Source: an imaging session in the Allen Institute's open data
# A fixed head and a moving eye: how gaze shapes the middle depths of mouse visual cortex

One neuron in this recording seems unable to settle on a favourite scene. Shown the same film thirty times, it fires at the twelfth second on some repeats and at the twenty-first on others. The explanation lies in the eye. The mouse's head was fixed, but its gaze jumped sideways and stayed there, often for tens of seconds. With the eye to one side the cell answered the first scene, and with the eye to the other it answered the second.

The population behaves the same way. A gaze shift of about ten degrees changed its response to the film far more than half an hour of elapsed time did. More surprisingly, some cells followed where the eye was pointing even when the screen was blank. The session also caught a long run during full-screen gratings, which kept the population as quiet as it was at rest before a grey screen.

## The circuit and the experiment

The cells are excitatory neurons 242 to 322 micrometres deep in the primary visual cortex of one 111-day-old male mouse. Judged by depth alone, this is lower layer 2/3 and perhaps the top of layer 4. From other work, such cells combine input relayed from the thalamus with local excitation and inhibition, and pass the result to deeper layers and higher visual areas. Each is driven from a small region of the retina, its receptive field.

The cells made the calcium indicator GCaMP6s, which brightens when they fire. Six planes were imaged six times a second for an hour in the Allen Institute's V1 Deep Dive project. Many cells showed up in several planes, and 2,884 outlines reduced to about 1,680 distinct neurons.

The mouse had no task and ran 19% of the time. It saw drifting gratings, either filling the screen or confined to a patch, as well as flashed light and dark spots, photographs, a 30-second film and five minutes of plain grey. Measurements below come from this one session. Other studies are named where they are used, and the mechanisms are interpretations.

## 1. Receptive fields travel with the eye

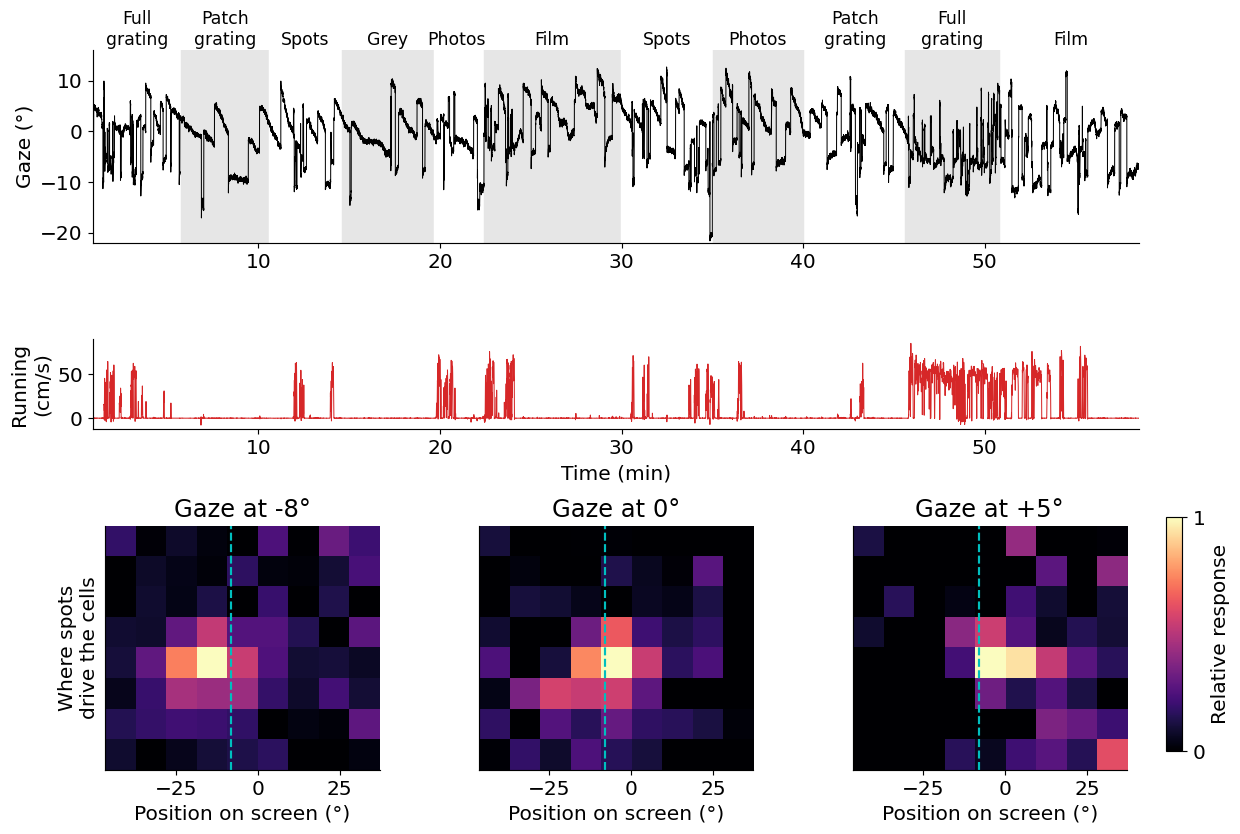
The eye made 274 jumps, or saccades, with a median size of 8°. They came about once every 26 seconds at rest and once every 5 seconds around running. Between jumps the eye crept slowly back towards the middle. Nearly all the movement was horizontal, and the central 90% of gaze positions spanned 18°. Running also moved the average gaze by 6°, so a running mouse and a resting mouse were looking at different parts of the screen.

The lower panels show the consequence: the region in which spots drove the cells slid across the screen with the eye, past the fixed dashed line. That slide supplies the scale for all gaze angles given here, taking each spot to be the standard 9.3° wide. Two spot sessions about 20 minutes apart gave the same scale to within about 5%. Zero is the median gaze, and the sign only distinguishes the two sides.

Measured against the screen, 26% of cells had a detectable receptive field. Measured against the retina, 38% did. Among 303 clearly mapped cells, allowing for gaze improved the prediction of withheld responses in 92%, and roughly doubled the variance explained, although this stayed below a tenth.

The mechanism is ordinary optics, since the cortex is wired to the retina and the retina moves. What matters is the size of the effect. One typical saccade carried a receptive field almost a whole spot away.

## 2. A few degrees of gaze change which cells respond

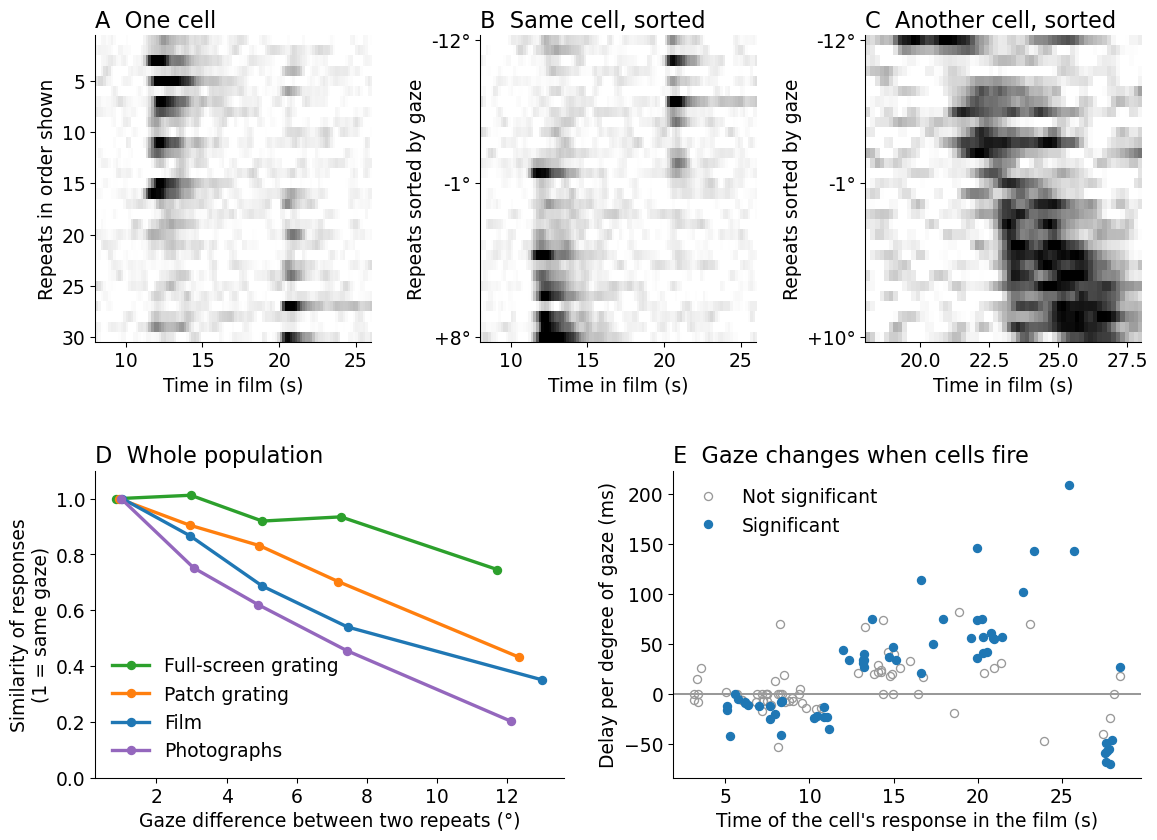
Panels A and B show the cell from the opening, with darker shading for more activity. Its erratic responses become orderly once the repeats are sorted by gaze. Average gaze differed by 6° between the first and last fifteen repeats, but the response at the twelfth second followed gaze closely within the first fifteen alone.

Across the population, two viewings of the same second of film produced activity patterns that correlated at 0.35 when gaze agreed to within 2°. When gaze differed by more than 9°, the correlation was 0.12. Such mismatches were common, making up 31% of comparisons. Arousal does not explain the loss: with the mouse still and its pupil size matched, the values were 0.39 and 0.12. Nor does slow change in the recording, because back-to-back repeats gave 0.39 and 0.14.

The loss depended on the stimulus (panel D). The same gaze mismatch removed about 80% of the similarity for photographs, 65% for the film and 57% for the grating patch. For full-screen gratings, which allowed few comparisons, it removed only about 25%. This contrast is what a retinal cause predicts. Shifting a photograph puts new content in each receptive field, whereas shifting a large drifting grating changes little except its phase.

One second of population activity, at a known point in the film, revealed the gaze on a withheld repeat with a median error of 1.4°, against 4.4° for a fixed guess. Information about the film suffered without vanishing. Using another repeat as a template, the pattern identified the correct second out of thirty 89% of the time at matched gaze, and 41% of the time when gaze differed by more than 13°.

Gaze was not the only influence. In the average film-responsive cell, the film alone predicted 11% of the variance on withheld repeats. Adding gaze raised this to 17%, adding running and pupil size instead raised it to 16%, and both together gave about 20%. Most single-cell variation, which includes measurement noise, remains unexplained. Still, part of what looks like cortical unreliability is a faithful response to a different retinal image.

## 3. Gaze also changes when a cell fires

Some cells kept their response to a scene but moved it in time. The cell in panel C fired seconds later with the eye at one extreme than at the other. Of 127 cells with a response distinct enough to time, 60 shifted significantly with gaze. Their median shift was 40 milliseconds per degree, or about a third of a second for a typical saccade. The largest was about 210 milliseconds per degree.

The direction of the shift depended on the moment in the film (panel E). Among shifting cells that responded before 11.5 seconds, 20 of 21 fired earlier as gaze became more positive. Between 11.5 and 26 seconds, all 31 fired later. The sign then reversed briefly in a cluster of seven cells at 27 to 28 seconds, before responses in the closing seconds shifted later again.

A general change in excitability could hardly produce these reversals. Moving scenery would. An edge travelling across the screen reaches a displaced receptive field early or late according to its direction, and slower edges give larger delays. On this reading the middle of the film contains motion at roughly 20° per second, opposite in direction to the motion before it. That is a prediction, because the film's frames were not available to check.

## 4. Some cells signal eye position on a blank screen

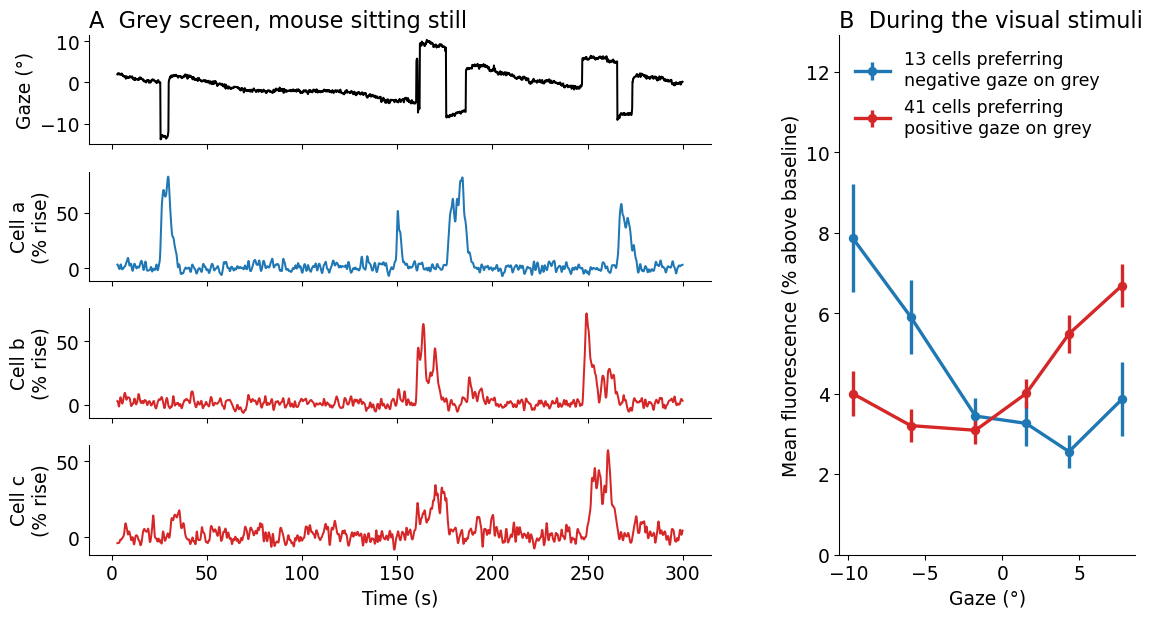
If gaze acted only by moving the picture, it should stop mattering when the screen is uniform. It did not. During five minutes of grey, with the mouse sitting still, 54 cells (3%) followed eye position with a correlation stronger than 0.3. Sliding the eye record out of register typically gave two or three such cells, and never more than 11. Forty-one preferred one side and 13 the other. The three strong examples in panel A became active when the eye reached their side and were often active for much of its stay.

The population tracked gaze in withheld stretches of grey with a correlation of 0.76. That period held only ten saccades, so the better test is the rest of the hour. There, 47 of the 54 cells kept the same side preference, though with individual correlations of only about 0.1 (panel B shows the group averages). A readout built only from the grey period followed the resting mouse's gaze during the visual stimuli with a correlation of 0.51, after allowing for pupil size and background fluorescence. Misaligned records reached at most 0.14. The readout worked for every kind of stimulus, including full-screen gratings, but poorly during a short loop of twelve photographs. It still reached 0.43 without the 54 cells, so a weaker version of the signal is spread more widely.

This was more than a brief response to the saccade. The signal built up over about a second, and for the first few seconds reflected the jump just made at least as much as the position reached. It was still strong 10 to 20 seconds later, when it mainly reflected position, and weakened beyond that. Movement of the brain is an unlikely main cause. Tissue displacement should arrive with the saccade, and about four-fifths of this signal came from the 15% of the time when a given cell was visibly active. Nearly half of the 54 cells also had ordinary receptive fields.

Miura and Scanziani (2022) showed that the pulvinar, a thalamic nucleus, sends mouse visual cortex a non-visual signal about saccade direction. A sustained copy of the eye's motor command, or feedback from its muscles, could similarly explain these cells. It would give later areas what they need to tell a moved eye from a moved world. This is a guess, since a fixed feature such as the screen's edge or uneven brightness could supply a visual cue to eye position. Darkness was not tested. In the final minute the pupil widened as though the screen had dimmed, and the readout still followed the eye, but through only one saccade.

## 5. Running doubles large transients, but adds less under full-screen gratings

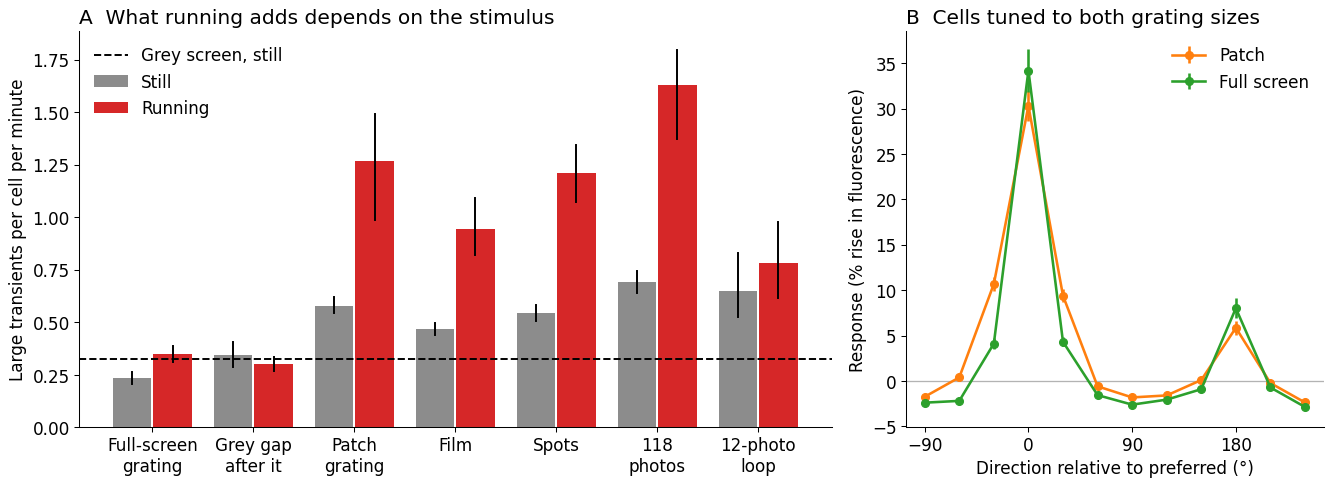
Activity here is counted as large calcium transients, abrupt rises well clear of the noise. Running, with the arousal that accompanies it, raised their rate from 0.47 to 0.94 per cell per minute during the film, and from 0.54 to 1.21 during the spots (panel A). Average fluorescence, stripped of all background glow, rose less, by about a third.

While a full-screen grating was showing, running raised the rate about 1.5-fold, from 0.23 to 0.35. That only brought the cells to the level of a resting mouse facing a grey screen. In the one-second grey gaps between gratings, running added nothing.

There was no shortage of running. The mouse ran for more than five minutes during the full-screen blocks, including 83% of the second, and the boost was similar within the first block alone. The contrast with film and spots survived restricting gaze to a common range and leaving out saccades. It was also present in the first five seconds of running bouts, so it does not just reflect a boost fading over a long run.

Large gratings in fact quietened many cells. Averaged over all directions, they lowered fluorescence in 13% of cells and raised it in 2%. At rest, transients were rarer during a grating than in the grey gap after it, at 0.23 against 0.34 per minute. Yet the cells that a grating suited responded strongly, and running strengthened them further. In cells tuned to both grating sizes, the preferred full-screen response grew from a 27% rise in fluorescence to 37%.

Inhibition recruited by large stimuli is one possible cause of the low rate and the smaller boost. Dipoppa and colleagues (2018) found that running boosts somatostatin interneurons, which inhibit excitatory cells, when stimuli are large. With small stimuli it instead boosts VIP interneurons, which inhibit the somatostatin cells. Extra inhibition could therefore offset part of the extra drive under a large grating. The patch did show a doubling, but on only nine seconds of running.

No interneurons were recorded here, and size alone cannot be the rule. Ayaz and colleagues (2013) found that running weakens suppression by large stimuli. In this session the film, also a large stimulus, allowed a full doubling. So did a set of 118 photographs, whereas the rapidly repeating loop of twelve showed little boost, about 1.2-fold. Each photograph result rests on less than a minute of running.

## 6. A larger grating narrows tuning and changes which cells respond

About 35% of cells were tuned to full-screen gratings and 37% to the patch, but only about 20% to both. Cells picked for their response to either size lost about a third of it at the other. Enlarging the stimulus thus changed which cells responded.

The shared cells had similar peak responses to the full screen and the patch, 34% and 30% (panel B). Their selectivity differed. Measured above the response to a grating at right angles, turning the grating 30° from the preferred direction left 37% of the response with the patch and only 18% with the full screen. Full-screen tuning was equally narrow at rest and during running.

Inhibition from the surround may trim weak responses more than strong ones. Part of the explanation is probably in the stimulus, however. A small patch holds few stripes and so defines orientation less exactly. In keeping with this, the broadening was greatest for coarse stripes, where the patch left 50% of the response against 23% for the full screen. For fine stripes the figures were 23% and 13%.

## 7. Preferences hold, with at most a small drift

Of 241 cells tuned to full-screen gratings at the start, 84% preferred the same one of six orientations 45 minutes later, where chance would give 17%. They did so although the mouse had gone from mostly resting to mostly running. For the patch, with its broader tuning and greater sensitivity to gaze, the figure was 62%. Among 349 reliable film cells, 77% kept their best moment to within a second across two blocks 29 minutes apart.

Some change remained. With horizontal gaze, pupil and running matched between two viewings, film patterns correlated at 0.42 within a block and 0.35 between blocks. The size of this drop is uncertain, with a 95% interval of about 0.01 to 0.15. The eye also favoured different positions in the two blocks, including a vertical offset of about 1°. Allowing for where it pointed and for the level of arousal cut the drop to about 0.03, at the limit of detection. Half an hour cost at most as much similarity as a gaze difference of 2° to 4°.

Marks and Goard (2021) found that film responses drift over weeks while grating responses stay stable, and that eye movements did not account for this. Sadeh and Clopath (2022) argued that changing behaviour contributes to apparent drift. Over the half hour examined here, the large, reversible effect of behaviour dominated. Any remainder might be adaptation, plasticity or a slight change in the recording.

## 8. Cells are rarely active, but few ignore everything

The median cell produced a large transient once every 2.2 minutes, and nine in ten cells fell between 0.09 and 1.4 per minute. The median transient raised fluorescence by 50% and fell by half in about a second. One in a hundred exceeded 200%. These events probably reflect bursts, with most single spikes going uncounted.

In a typical second, 0.8% of the cells, or about 13, began such an event. The share never much exceeded 6%, and the openings of the two film blocks were among the busiest moments. The busiest tenth of cells supplied only 27% of transients, so the work was widely shared.

Gratings, spots and photographs each gave selective responses in roughly a third of cells per test. The film, with its thirty repeats, detectably modulated 88%, though often faintly: only 40% passed on large transients alone. Just 10% of cells responded to all four kinds of stimulus, and 14% responded only to the film.

Only 50 cells, or 3%, passed none of these tests, a share that rises to about 12% if faint film responses are not counted. The 50 were mostly not silent, since 41 produced at least five large transients. They were dimmer than the rest, and made up 5.5% of the quarter with the weakest signals against 1.2% of the strongest quarter. Cells that never fired would probably have escaped detection altogether. Among those that can be seen, there is little sign of a separate non-visual class. The likelier picture is of narrowly selective cells held below threshold most of the time, each firing when the scene and the direction of the eye together put the right feature in its receptive field.

